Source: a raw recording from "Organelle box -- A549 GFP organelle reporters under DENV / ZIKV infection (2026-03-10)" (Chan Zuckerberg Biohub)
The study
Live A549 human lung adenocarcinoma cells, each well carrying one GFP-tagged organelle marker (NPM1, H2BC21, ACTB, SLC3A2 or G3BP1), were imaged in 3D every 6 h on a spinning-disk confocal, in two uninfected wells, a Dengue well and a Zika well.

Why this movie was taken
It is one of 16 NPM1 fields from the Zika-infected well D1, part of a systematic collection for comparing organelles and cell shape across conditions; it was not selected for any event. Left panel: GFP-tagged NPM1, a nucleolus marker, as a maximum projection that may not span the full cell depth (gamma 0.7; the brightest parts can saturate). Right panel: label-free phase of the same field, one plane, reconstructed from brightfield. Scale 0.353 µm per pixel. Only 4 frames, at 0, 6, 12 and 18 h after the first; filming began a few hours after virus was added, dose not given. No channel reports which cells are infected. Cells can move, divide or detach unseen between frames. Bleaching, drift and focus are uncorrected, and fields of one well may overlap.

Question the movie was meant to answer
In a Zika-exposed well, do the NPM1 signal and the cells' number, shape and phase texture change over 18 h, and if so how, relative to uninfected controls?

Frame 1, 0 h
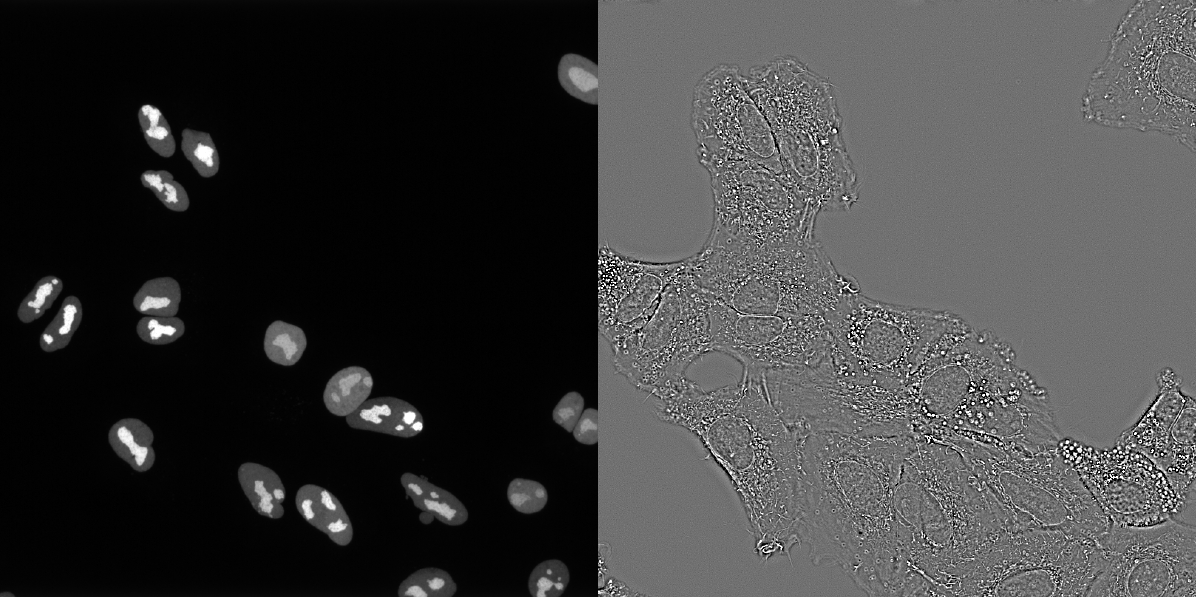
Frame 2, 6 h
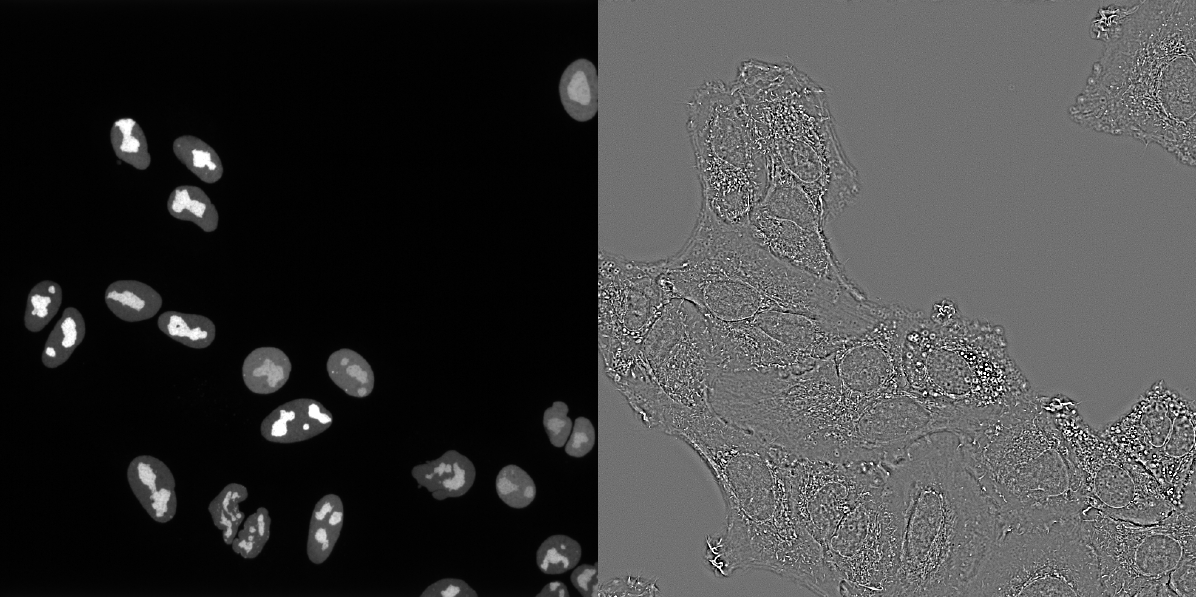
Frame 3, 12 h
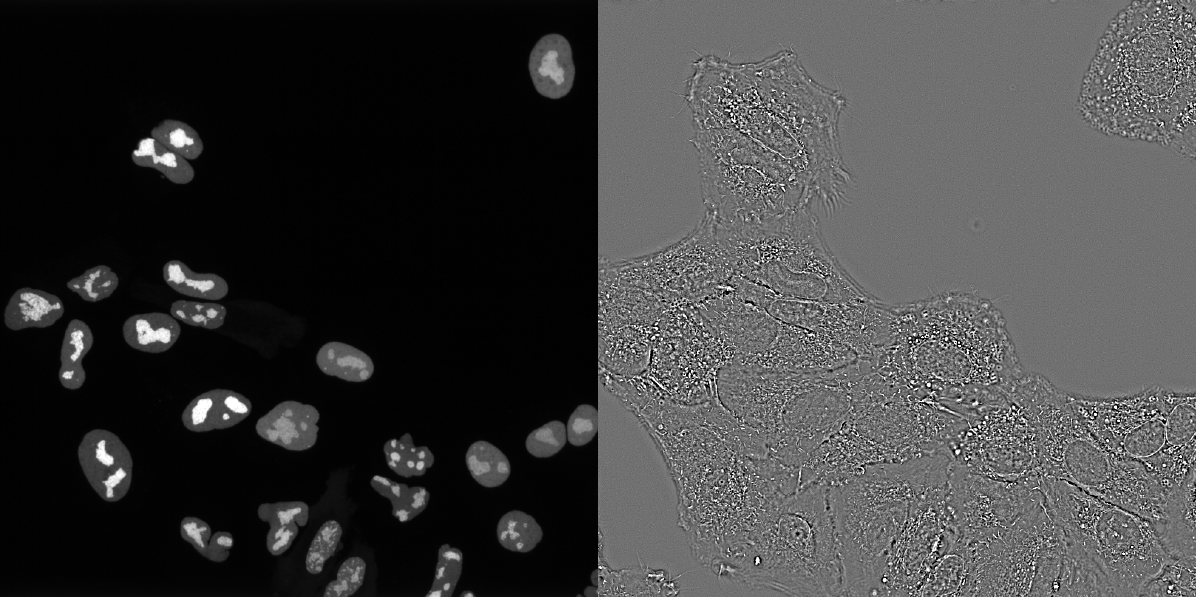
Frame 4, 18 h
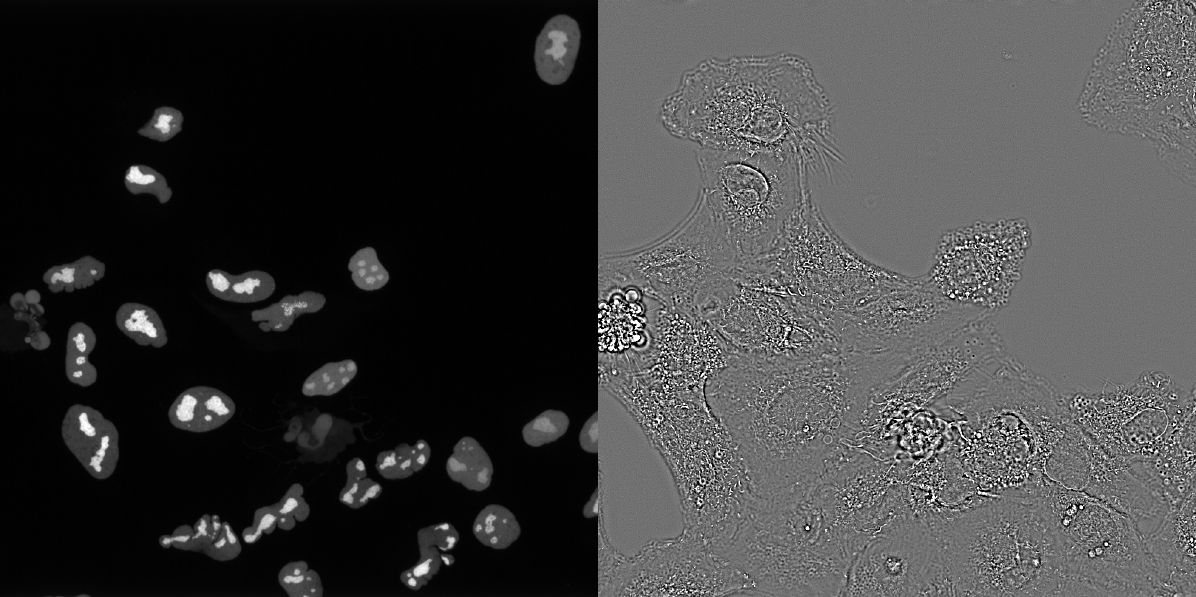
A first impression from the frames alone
Nuclei become scalloped, knobbly or bent by 18 h while most keep ordinary NPM1-rich nucleoli. About half of the surviving nuclei are irregular at 18 h, against roughly one in fifteen at 0 h, yet NPM1 stays in lobed nucleoli. The notes' outline measure rose from 6 of 43 to 28 of 57 in three fields of the Zika well, and from 2 of 36 to 10 of 55 in three uninfected fields. Envelope shape therefore appears to change separately from nucleolar organisation. Perinuclear viral factories, altered lamina or actomyosin traction, or faulty nuclear reassembly could each explain this. A well effect is not excluded, and nothing marks infected cells.

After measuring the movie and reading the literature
Lumpy nuclei are often newly divided ones
Lumpy nuclei increased from 1 of 15 to 12 of 21 living cells over 18 hours in this Zika-exposed field, but they also increased in uninfected wells, and about half of all those counted (24 of 44) had been born by cell division during filming, so a Zika effect is only a hint.

What failed comes first. At 18 h the whole-population difference between Zika and uninfected fields is not significant: 26/54 against 12/40 irregular living nuclei, p=0.09, without allowing for clustering. One of three Zika fields did not rise. No infection marker, lamin stain, second Zika well or blind score exists here.

The shape change itself is real. In the main field, living nuclei with solidity below 0.93 went from 1/15 to 12/21, and viewing agrees. My earlier 14/23 included two dying fragments. Irregular nuclei keep bright, lobed nucleoli much like irregular uninfected ones. Uninfected fields rose from 1/9 to 6/17 and 1/12 to 6/23, Dengue from 2/14 to 6/19.

Could the image processing make it? GFP is a maximum projection that may miss depth, so tilted, overlapping or folded lobes cannot be told from true notches. Smooth and scalloped nuclei share frames, and all wells share the projection, so it is unlikely to create the rise, but 3D outline is untested.

Linking nuclei by hand shows that division contributes. Of 44 irregular nuclei in six fields, 24 were born during filming, 10 traced back undivided and 10 could not be assigned. Newborns were irregular in 24/44, undivided nuclei in 10/47 (p=0.001; by division p=0.009). The contrast is strongest in Zika (11/12 vs 9/33); as counts it is not significant in uninfected (9/23 vs 1/8) or Dengue (4/9 vs 0/6) fields alone. Freshly divided, scalloped nuclei do appear in uninfected wells. With 6 h gaps no mitosis was watched; faulty or incomplete nuclear reassembly is inference.

A virus-linked layer is a lead only. In Zika fields 3 and 4 all 8 divisions left irregular nuclei on average, against 5/13 in two uninfected fields (p=0.007). This is post hoc, unblinded and from one well. The suggestion that Zika daughters fail to smooth weakened from p=0.010 to 0.051 when related nuclei were grouped, and Dengue daughters resembled Zika ones. Four undivided bent nuclei in the main field remain open to viral factories or traction.

No paper accompanies the record. The nearest work opened, PMC9093132, reports division-dependent multilobed nuclei in ZIKV neural progenitors, milder in other lines. What is left is a possible A549 case with nucleoli retained: a new case of a known kind.

Decisive test: blind 3D shape of daughters by time since division in independent wells, then viral antigen in the same cells. Equal shape in antigen-positive and antigen-negative daughters would refute a virus component.

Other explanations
1. Ordinary A549, colony or well variation, no virus effect. For: irregular nuclei in every well, no rise in ZIKV_13, pooled p=0.09. Against: 8/8 vs 5/13 divisions, but only two fields each. About 50% for the excess over controls; compatible with division.
2. Perinuclear viral factory, cytoskeletal ring or traction bending undivided nuclei. For: 9/33 undivided Zika nuclei irregular vs 1/8 uninfected; Mann-Whitney p=0.035, Fisher p=0.65; kidney-shaped ZIKV nuclei are cited in PMC7354628. Against: several irregular ZIKV_4 and ZIKV_13 nuclei already were irregular at 0 h; multi-notched outlines are not single dents. About 10% as main cause; open for the 4 undivided bent nuclei in the main field.
3. Imaging stress causing bad mitoses in all wells. For: controls rise. Against: only four time points. Untestable here; about 10%.
4. Crowding. Several bent nuclei lie in the dense lower island, beside smooth ones; density was not matched. About 10%.
5. Segmentation, touching or dying nuclei. This did inflate counts (main 14/23 became 12/21; Dengue 9/22 became 6/19), but direct viewing and the corrected rise remain. About 3%.

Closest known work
NEAREST: PMC9093132 (opened, passages read): ZIKV gives multilobed nuclei, micronuclei and chromosome bridges in human neural progenitors, obvious from 12 h, attributed to mitotic catastrophe and reduced by a CDK1 inhibitor. Same: lobed nuclei linked to division. Differs: fixed, NS1-stained cells; gross defects were fewer and milder in U-2 OS, Vero and HEK293; a search of the text for A549 returned no passage on it. Left as possibly new: the A549 case, followed live, with NPM1 nucleoli retained.
PMC5180086 (opened, passages): live H2B imaging of ZIKV neural progenitors shows laggards, micronuclei and multipolar divisions. Differs: cell type; no later outline measure.
PMC5303270 (opened, passages): ZIKV raises centriolar foci and multipolar spindles in HeLa and CHME-5; similar phenotypes with dengue in HeLa. Differs: no nuclear outline over time.
PMC7354628 (opened, passages): cites kidney-shaped nuclei in ZIKV cells (Cortese 2017, not opened; not found) and NS3-lamin association. Differs: not linked to division.
PMC13761373 (opened, abstract passage only): nuclear blebs typically form within 12 h after mitosis, without virus. Same: timing.
PMC13517270, PMC8699624, PMC7381349 (opened, searched for nuclear-shape words): no nuclear-outline result found.

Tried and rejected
First segmentation by half-median intensity collapsed onto nucleoli and was discarded. Counts in a check included dying nuclei, merged pairs and fragments; corrected in a check. Pooled well comparison: not significant before (28/61 vs 11/38, p=0.14) or after correction (p=0.09). Failure of Zika daughters to smooth: p=0.010 by step, 0.051 by family, so no longer a claim. The word 'mostly' for division was dropped: 24/44. Blind scoring was not done. ZIKV_2, DENV_5, uninfected1_4 and uninfected2_15 were not opened (limit). Phase was not quantified.

